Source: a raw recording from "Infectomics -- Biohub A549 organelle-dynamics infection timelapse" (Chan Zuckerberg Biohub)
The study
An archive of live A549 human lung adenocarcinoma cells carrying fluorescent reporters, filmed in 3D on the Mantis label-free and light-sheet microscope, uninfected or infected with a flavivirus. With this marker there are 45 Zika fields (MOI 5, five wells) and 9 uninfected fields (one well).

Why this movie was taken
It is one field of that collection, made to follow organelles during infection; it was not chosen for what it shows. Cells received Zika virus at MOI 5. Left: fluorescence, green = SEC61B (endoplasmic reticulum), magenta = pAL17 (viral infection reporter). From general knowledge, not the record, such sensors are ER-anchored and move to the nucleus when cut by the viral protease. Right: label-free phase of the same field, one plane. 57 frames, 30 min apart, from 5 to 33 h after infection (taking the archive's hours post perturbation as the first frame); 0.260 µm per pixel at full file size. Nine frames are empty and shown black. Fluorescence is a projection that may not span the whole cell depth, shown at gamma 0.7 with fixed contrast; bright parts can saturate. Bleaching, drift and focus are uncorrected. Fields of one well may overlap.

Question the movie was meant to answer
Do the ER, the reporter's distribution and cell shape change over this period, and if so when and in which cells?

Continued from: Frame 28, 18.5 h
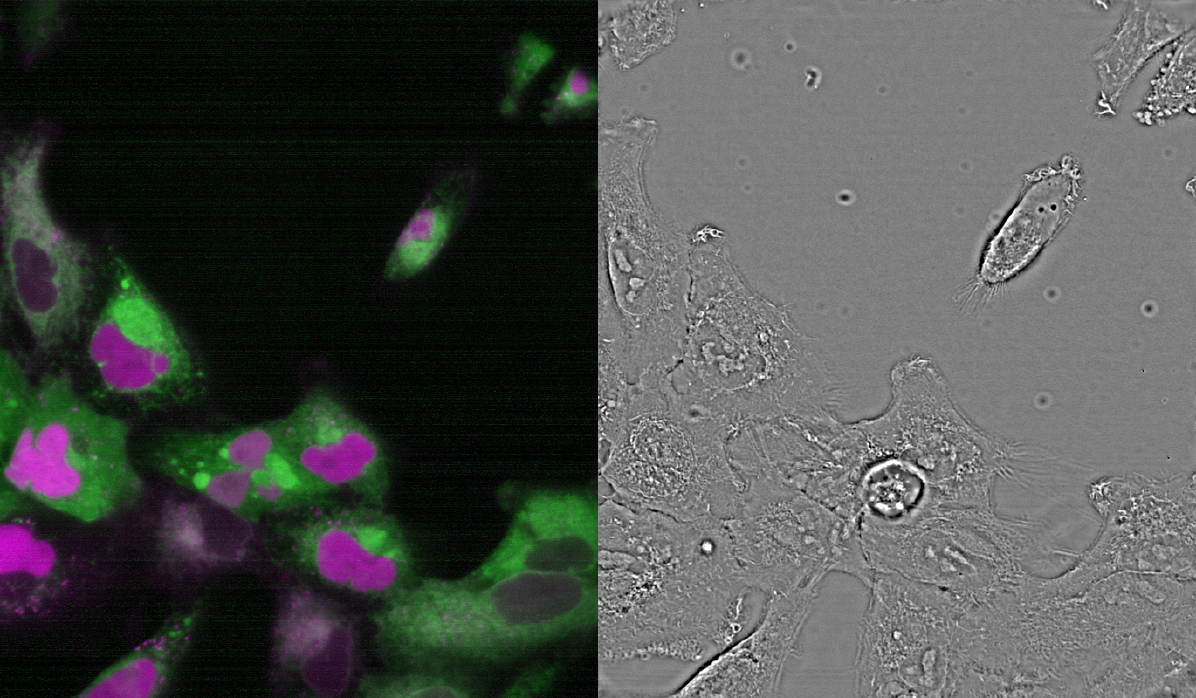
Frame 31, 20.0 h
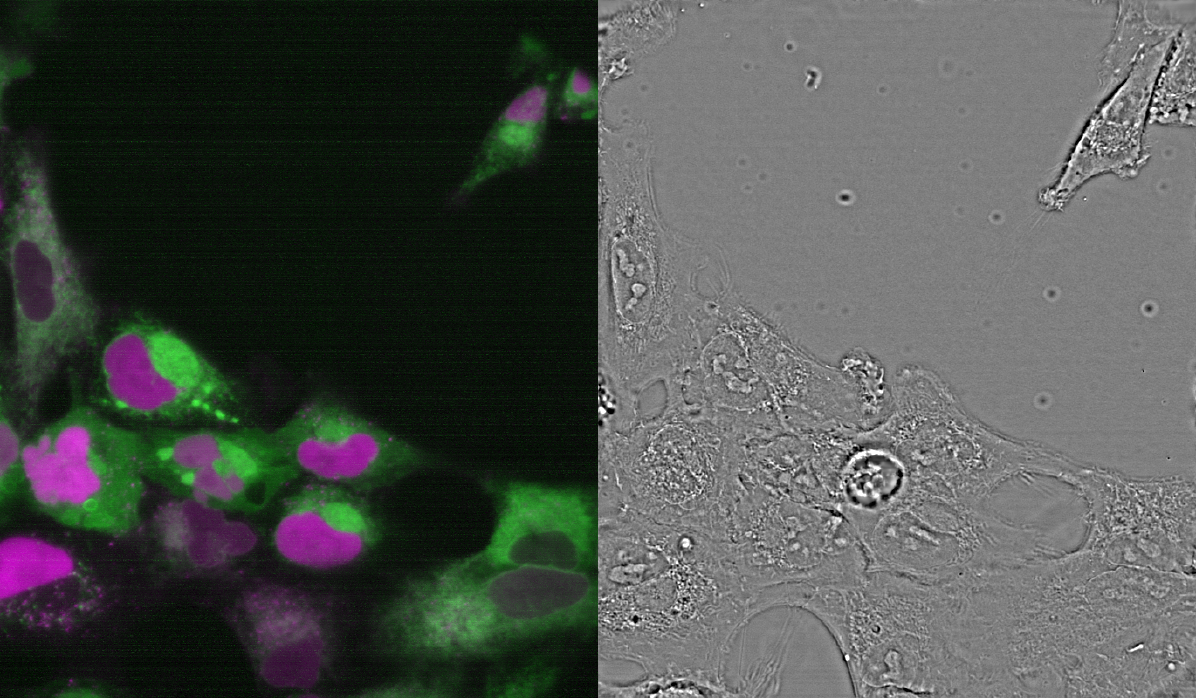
The mitotic daughter nearer the SEC61B-rich cell now begins to load its nucleus with pAL17, about five hours after dividing. That nucleus stayed dim and well below its perinuclear reporter through 19 h; by 20 h its signal has risen by about half and it has become lobed, so protease release is probably starting, though nuclear thickness or height could contribute. Its sister's nucleus stays at its post-division level and gains only against a dimming cytoplasm. The right-hand pair and upper left-hand cell remain dim.

Nuclear deformation proves partly reversible. The lower cell of the left-hand pair loses its distinct bud by 19.5 h, making a lasting micronucleus less likely, and its nucleus cups the compact ER while SEC61B globules line up along the advancing process. The protease-positive cell below the remnant smooths to an oval beside a tighter ER cap. A SEC61B ring, perhaps an ER-bounded vacuole or whorl, persists in the brightly lobed cell from 19 h.

The isolated cell elongates to touch its neighbours, then retracts its tail. A blebbing, SEC61B-positive body, probably a dying cell, appears at the left edge at 19.5 h.

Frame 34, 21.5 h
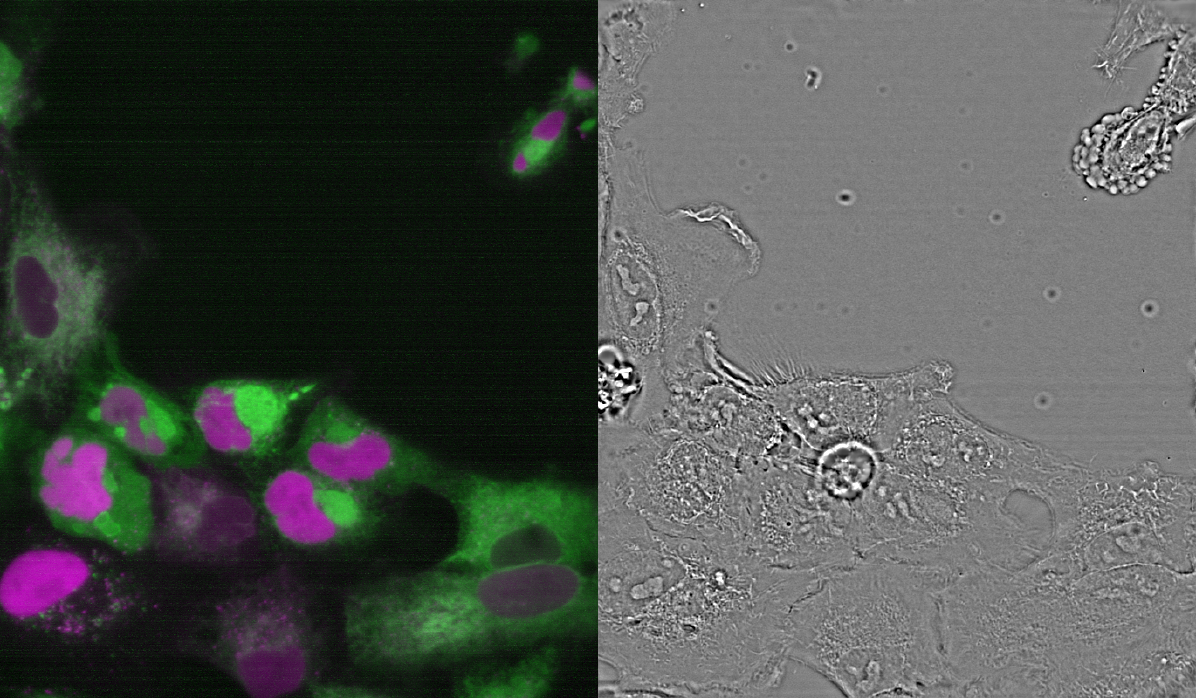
Protease-positive cells still migrate vigorously, carrying their compact ER with them. The lower cell of the left-hand pair slides past the SEC61B-rich cell, which shifts the opposite way. Its ER mass stays ahead of the nucleus and its globules stream into the leading tip. That placement suits a centrosome-Golgi region, around which Zika replication membranes may themselves collect. Its nucleus becomes notched while squeezing past, and the cell below the remnant goes from a smooth oval to a kidney shape around its ER, so both ER packing and crowding probably deform nuclei.

The isolated cell enters a second, longer bout of blebbing, from 20.5 h, and a small pAL17-positive body separates from its main nucleus by 21 h. This may be nuclear fragmentation in apoptosis, but the earlier recovery warrants caution.

Both mitotic daughters now probably release reporter. The one nearer the SEC61B-rich cell keeps loading its nucleus to 21 h, then dips at 21.5 h, perhaps through nuclear height or overlap. Its sister's nucleus brightens from 20.5 h and matches its cytoplasm by 21.5 h. The lower right-hand nucleus also brightens slightly. The upper left-hand cell extends a ruffled lamellipodium with its nucleus still dim.

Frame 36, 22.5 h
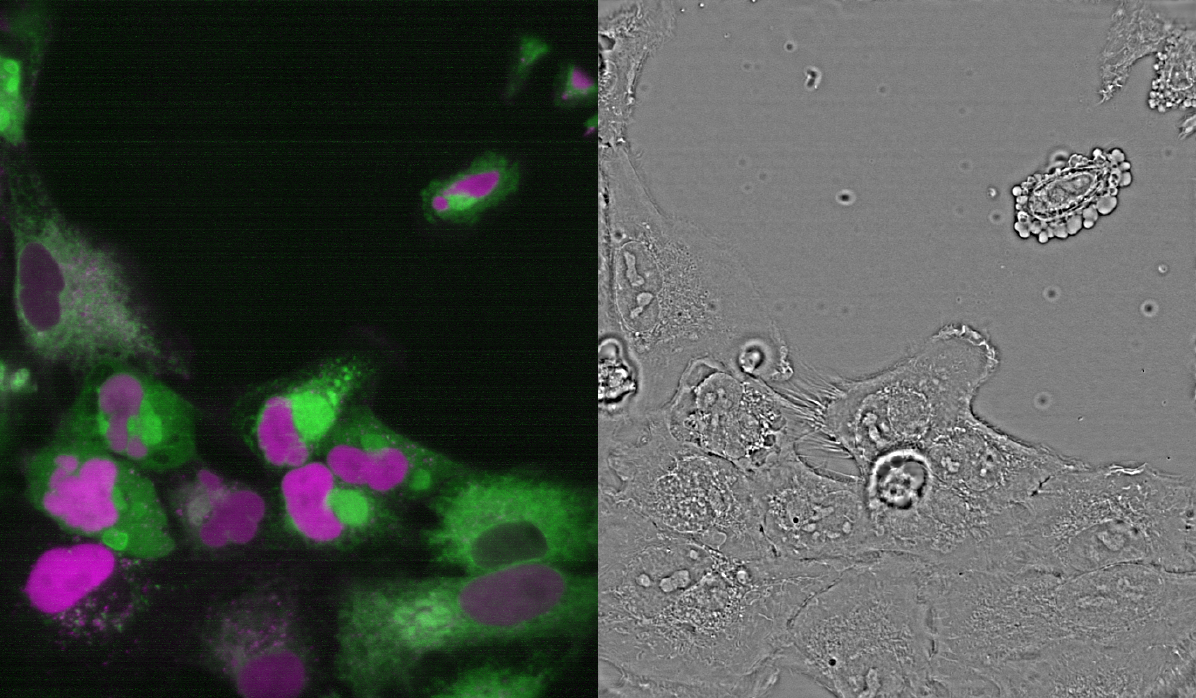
The mitotic daughter nearer the SEC61B-rich cell now shows convincing protease release: its nucleus fills with pAL17 by 22 h and exceeds its perinuclear reporter at 22.5 h, at more than twice its 19 h level. The nucleus also becomes lobed around the perinuclear reporter, so deformation accompanies release here too. Its sister's nucleus keeps rising as well. The lower right-hand cell joins them: its nuclear pAL17 has nearly doubled since 20 h and now matches its surrounding reporter, in a nucleus that is still a smooth oval. The upper left-hand and upper right-hand cells show none.

The isolated cell recovers from its second blebbing bout by 22 h, extending ruffles with its nuclear pAL17 gathered together, then blebs all over again at 22.5 h with a small nuclear body at one end. Such cycling weakens apoptotic fragmentation and favours repeated actomyosin contraction deforming a lobed nucleus.

The lower cell of the left-hand pair advances behind a ruffled lamellipodium, leaving retraction fibres. Its SEC61B globules fan into the front while the ER mass stays beside the nucleus. The SEC61B-rich cell rounds up, keeping its nuclear lobes without obvious stretching.

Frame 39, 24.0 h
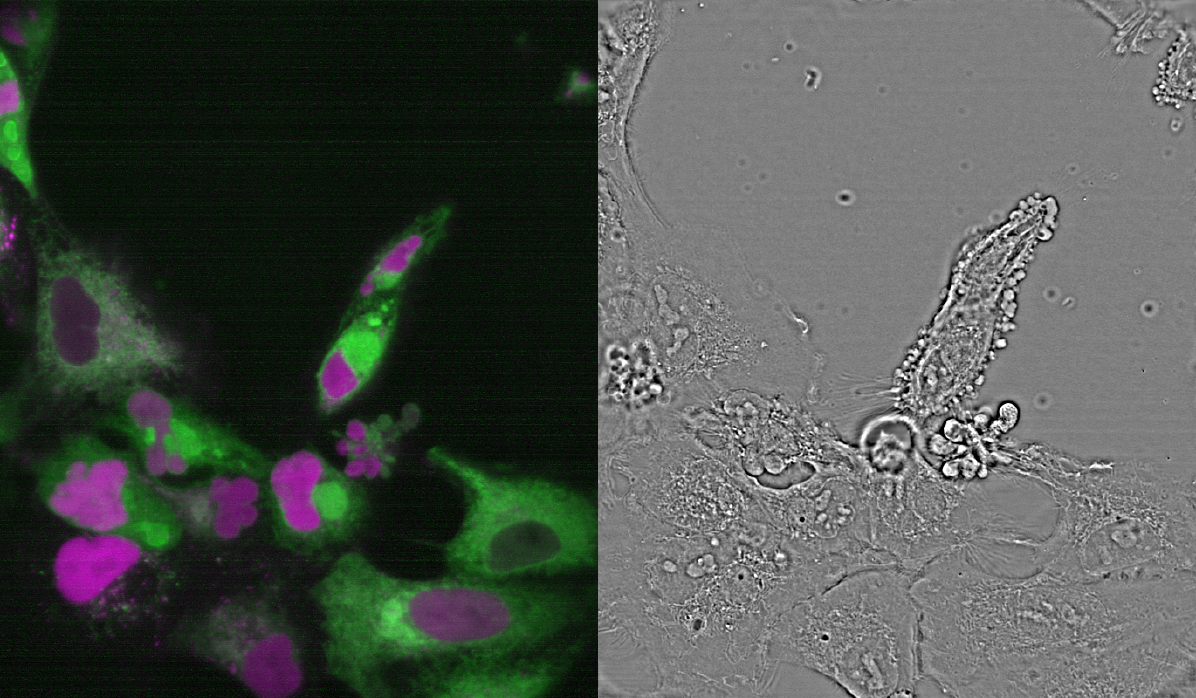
One protease-positive cell now dies, the first clear death here after pAL17 release. The SEC61B-positive cell beside the old remnant, bright in its nucleus since about 12.5 h, is still spread with a smooth, bean-shaped nucleus at 23.5 h. By 24 h it is a cluster of blebs holding several pAL17-filled bodies, with SEC61B in vesicle-like pieces. Such abrupt nuclear and cell fragmentation strongly suggests apoptosis, more than ten hours after release; infection is a plausible but unproven cause.

The lower cell of the left-hand pair reaches the blebbing isolated cell by 23.5 h. By 24 h both are stretched end to end, and blebs line both. Detachment and actomyosin contraction could explain this, though early death cannot be excluded. Its nucleus is compact behind a persistent ER mass, its lobes much reduced.

The SEC61B-rich cell re-extends, keeping its lobes and scattering globules forward. The nearer mitotic daughter keeps its bright, lobed nucleus, supporting sustained release. The upper right-hand cell loses contact with the dying neighbour and still has a dark nucleus.

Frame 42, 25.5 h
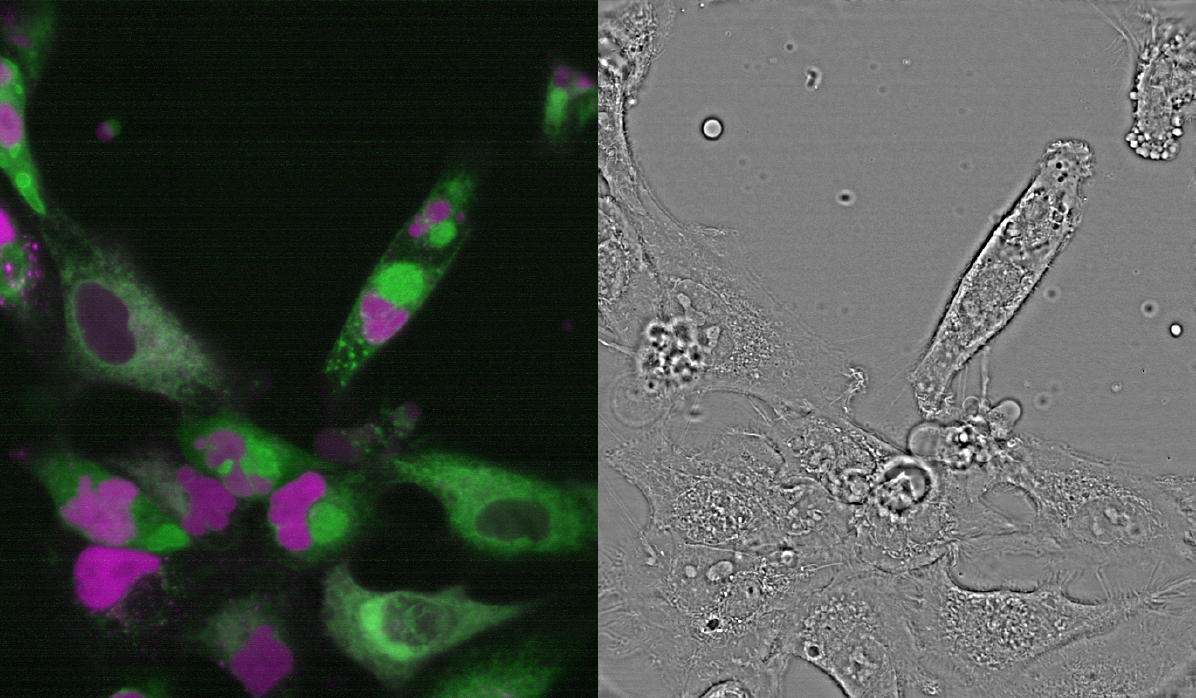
The lower cell of the right-hand pair has probably entered mitosis, after loading its nucleus with pAL17 to more than twice its level at 20 h, a clear sign of protease release. Between 25 and 25.5 h the cell retracts, that nucleus loses its even pAL17 fill and turns mottled, and the reporter rises across the cytoplasm. Nuclear envelope opening would mix the two pools; rupture or early injury remains possible, as it has not rounded and no chromosomes are resolved.

The two cells stretched end to end shorten sharply by 24.5 h, leaving retraction fibres, then re-elongate and lose most blebs by 25.5 h. This recovery argues against early death. The lower one's SEC61B globules now trail in its rear process, with the ER mass on the other side of the nucleus, further evidence that the two are separate structures.

The fragmented neighbour loses pAL17 and swells into pale bubbles, consistent with membrane leakage in secondary necrosis.

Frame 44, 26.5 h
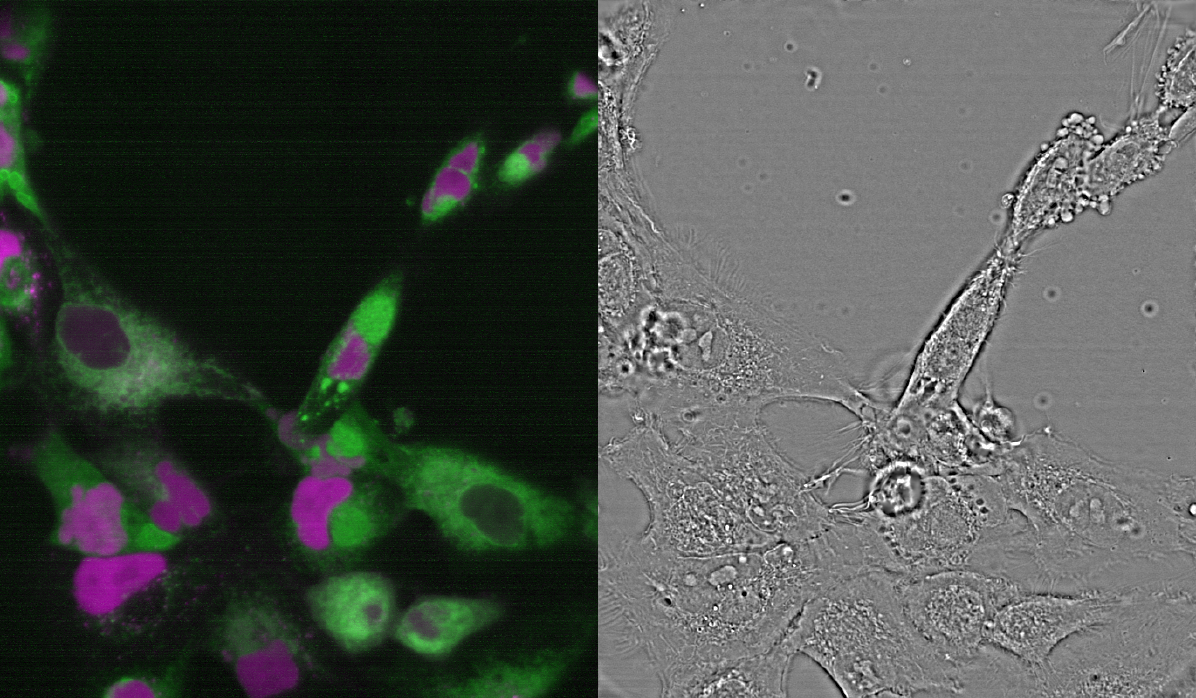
The lower cell of the right-hand pair divides, confirming the suspected mitosis and ruling out early injury at 25.5 h. By 26 h it has rounded on retraction fibres, with SEC61B swirling through its interior and no intact pAL17-filled nucleus. By 26.5 h two respreading daughters have small re-formed nuclei, dimmer than much of the surrounding reporter. Since the parent nucleus was strongly loaded, its released reporter is probably still mixed through the cytoplasm and awaiting re-import.

The SEC61B-rich cell pulls in its left side, leaving fibres, and passes under the elongated cell's tail. Its nuclear lobes spread around the compact ER and their pAL17 looks weaker, perhaps from crowding, height or leakage. In the elongated cell, rear SEC61B globules become fewer and larger, probably by coalescence, while the ER mass stays across the nucleus.

The isolated cell blebs again as it touches another blebbing cell, continuing its contractile cycling. The upper left-hand cell, still dim in its nucleus, sends a thin ER-containing process toward the cluster.

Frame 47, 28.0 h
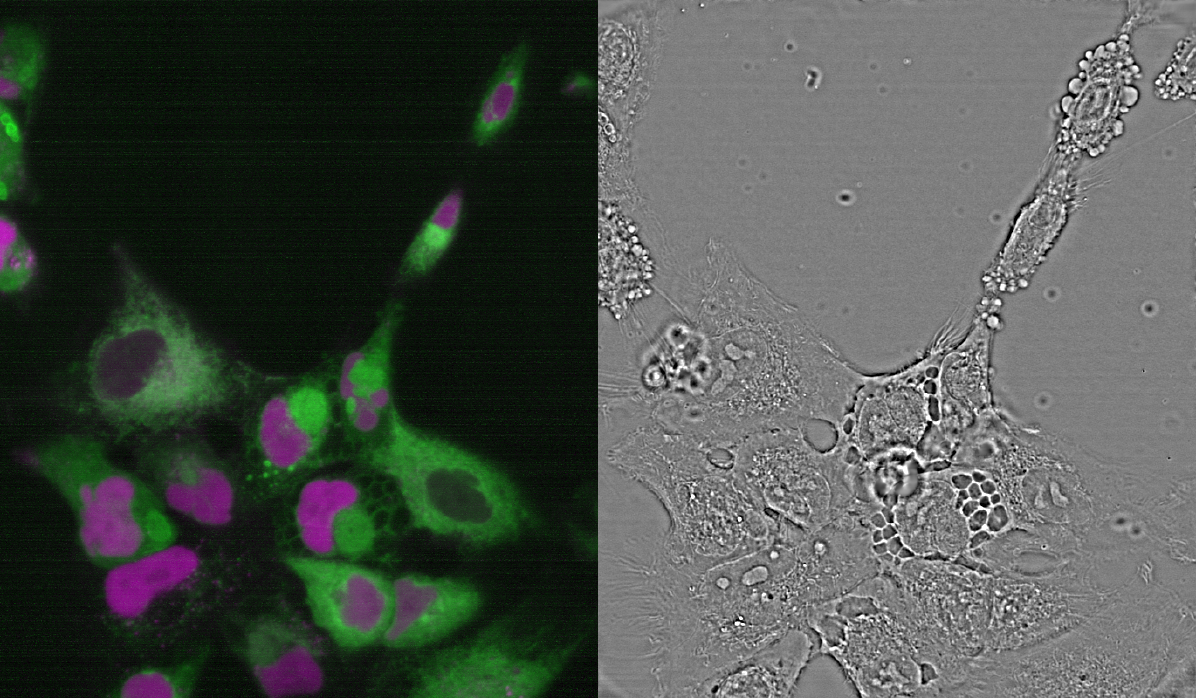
Zika-exposed cells here begin massive cytoplasmic vacuolation. The protease-positive cell below the remnant has only small rim vesicles at 26.5 h, but by 27 h large vacuoles crowd its periphery, and by 27.5 h SEC61B forms a honeycomb around their empty interiors. Its compact ER and bright kidney-shaped nucleus persist. Smaller clusters follow in the previously elongated cell and border the SEC61B-rich cell by 27–28 h, and large pale pockets open around the perinuclear cytoplasm of the farther mitotic daughter. Zika is known to cause paraptosis-like vacuolation from swollen ER (PMC6971992), which fits; however, ER squeezed between endosomal or macropinocytic vacuoles could look the same. None of these cells has yet died.

The new daughters of the lower right-hand cell load their nuclei with pAL17 by 27 h and retain it. Their level, close to the parent's before division and reached within about half an hour of re-forming nuclei, suggests re-import of reporter already cleaved.

The isolated cell smooths, then blebs again, while the upper right-hand and upper left-hand nuclei remain dark and their cells lack obvious vacuolation.

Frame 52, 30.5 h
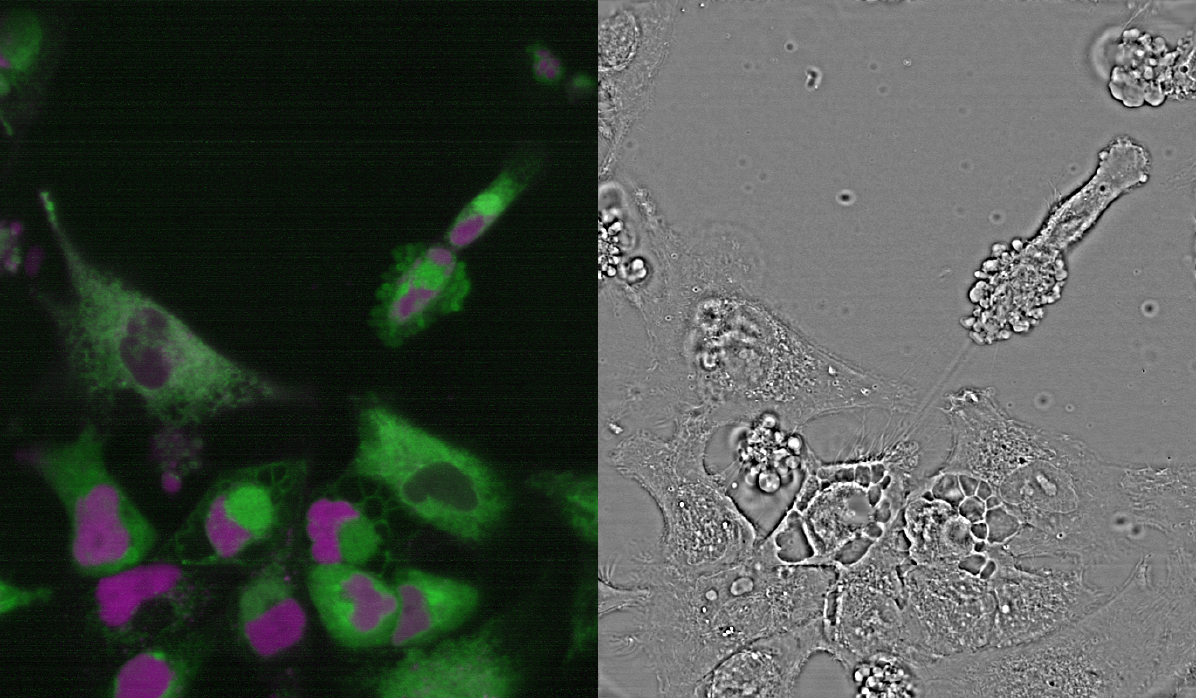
Vacuolation and death separate here: the most vacuolated cells stay attached, while a cell without obvious large vacuoles dies. The nearer mitotic daughter, beside the vacuolated pair, is spread with an intact kidney-shaped nucleus at 30 h; by 30.5 h it is a cluster of blebs with scattered pAL17 fragments. This strongly suggests apoptosis, about eight hours after convincing protease release.

In the previously elongated cell, vacuoles enlarge until SEC61B runs as thin strands between them, yet its compact ER and pAL17-filled nucleus persist, so the ER mass is not itself dilating. The farther daughter keeps its pale pockets and an intact bright nucleus.

The SEC61B-rich cell blebs from 28.5 h and leaves the cluster by 29.5 h, trailing retraction fibres. ER enters its blebs, while its pAL17-positive nucleus is compressed but still visible; its fate remains uncertain. The outermost blebbing cell, probably the isolated cell after its latest contact, rounds up at 28.5 h and its nuclear pAL17 splits into several pieces by 29 h. It may be dying, but its fading SEC61B could simply mean that a rounded cell rises out of the imaged depth.

The upper left-hand nucleus folds near old cell debris but, like the upper right-hand nucleus, stays dark.

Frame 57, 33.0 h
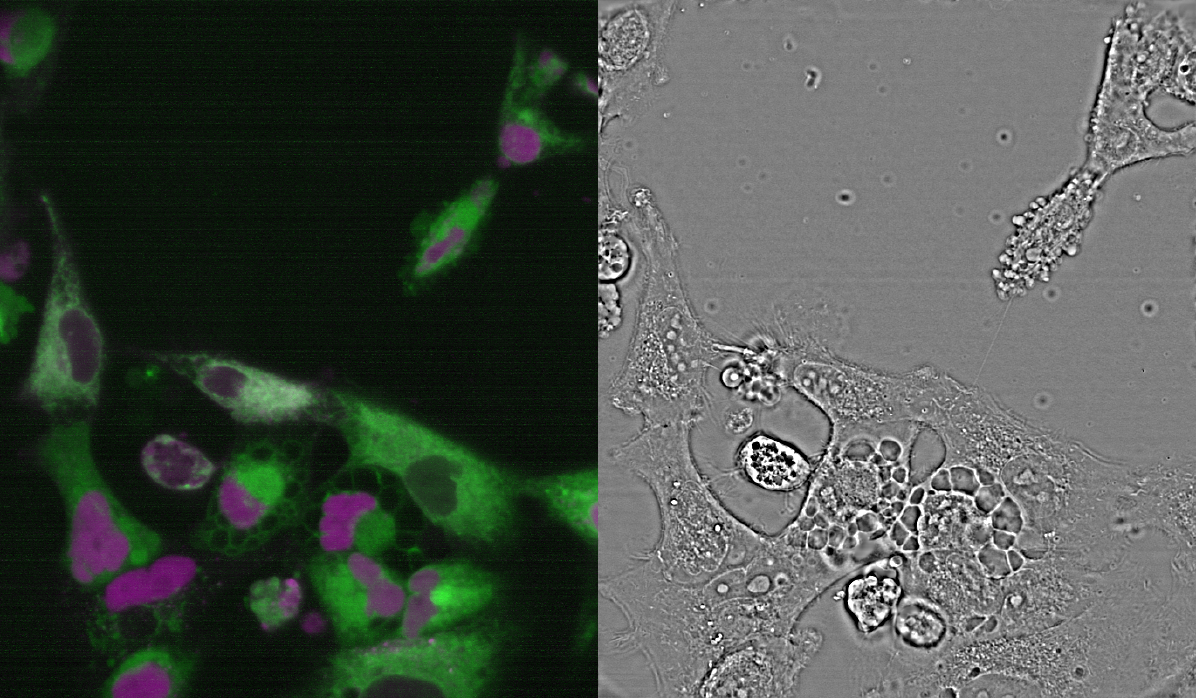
The two outcomes of this culture now sit side by side: a cell without clear protease release divides, while a protease-positive cell dies. In the upper left-hand cell, the folded dark nucleus disappears by 31.5 h as SEC61B and pAL17 mix through its interior. It rounds up on retraction fibres at 32 h and becomes two respreading daughters by 32.5 h. Both exclude pAL17 from re-formed nuclei, supporting absent or very low cleavage, whether through failed, delayed or restricted infection.

The farther mitotic daughter, below the vacuolated pair, is spread at 31.5 h with its pale pockets shrunken, but fragmented by 32 h, probably by apoptosis. Its sister fragmented at 30.5 h, so two cells born together loaded their nuclei and died within about two hours of each other. The sister becomes a smooth, pAL17-filled body with peripheral SEC61B clumps, suggesting its blebs merged or burst.

The left vacuolated cell's few angular vacuoles give way to many rounder ones, showing remodelling rather than steady swelling; its compact ER and pAL17-filled nucleus persist. The SEC61B-rich cell survives with smaller blebs, and its upper neighbour respreads. Beyond that neighbour, the rounded outermost cell flattens by 32.5 h with SEC61B visible again, so blebbing and signal loss alone do not mark death.

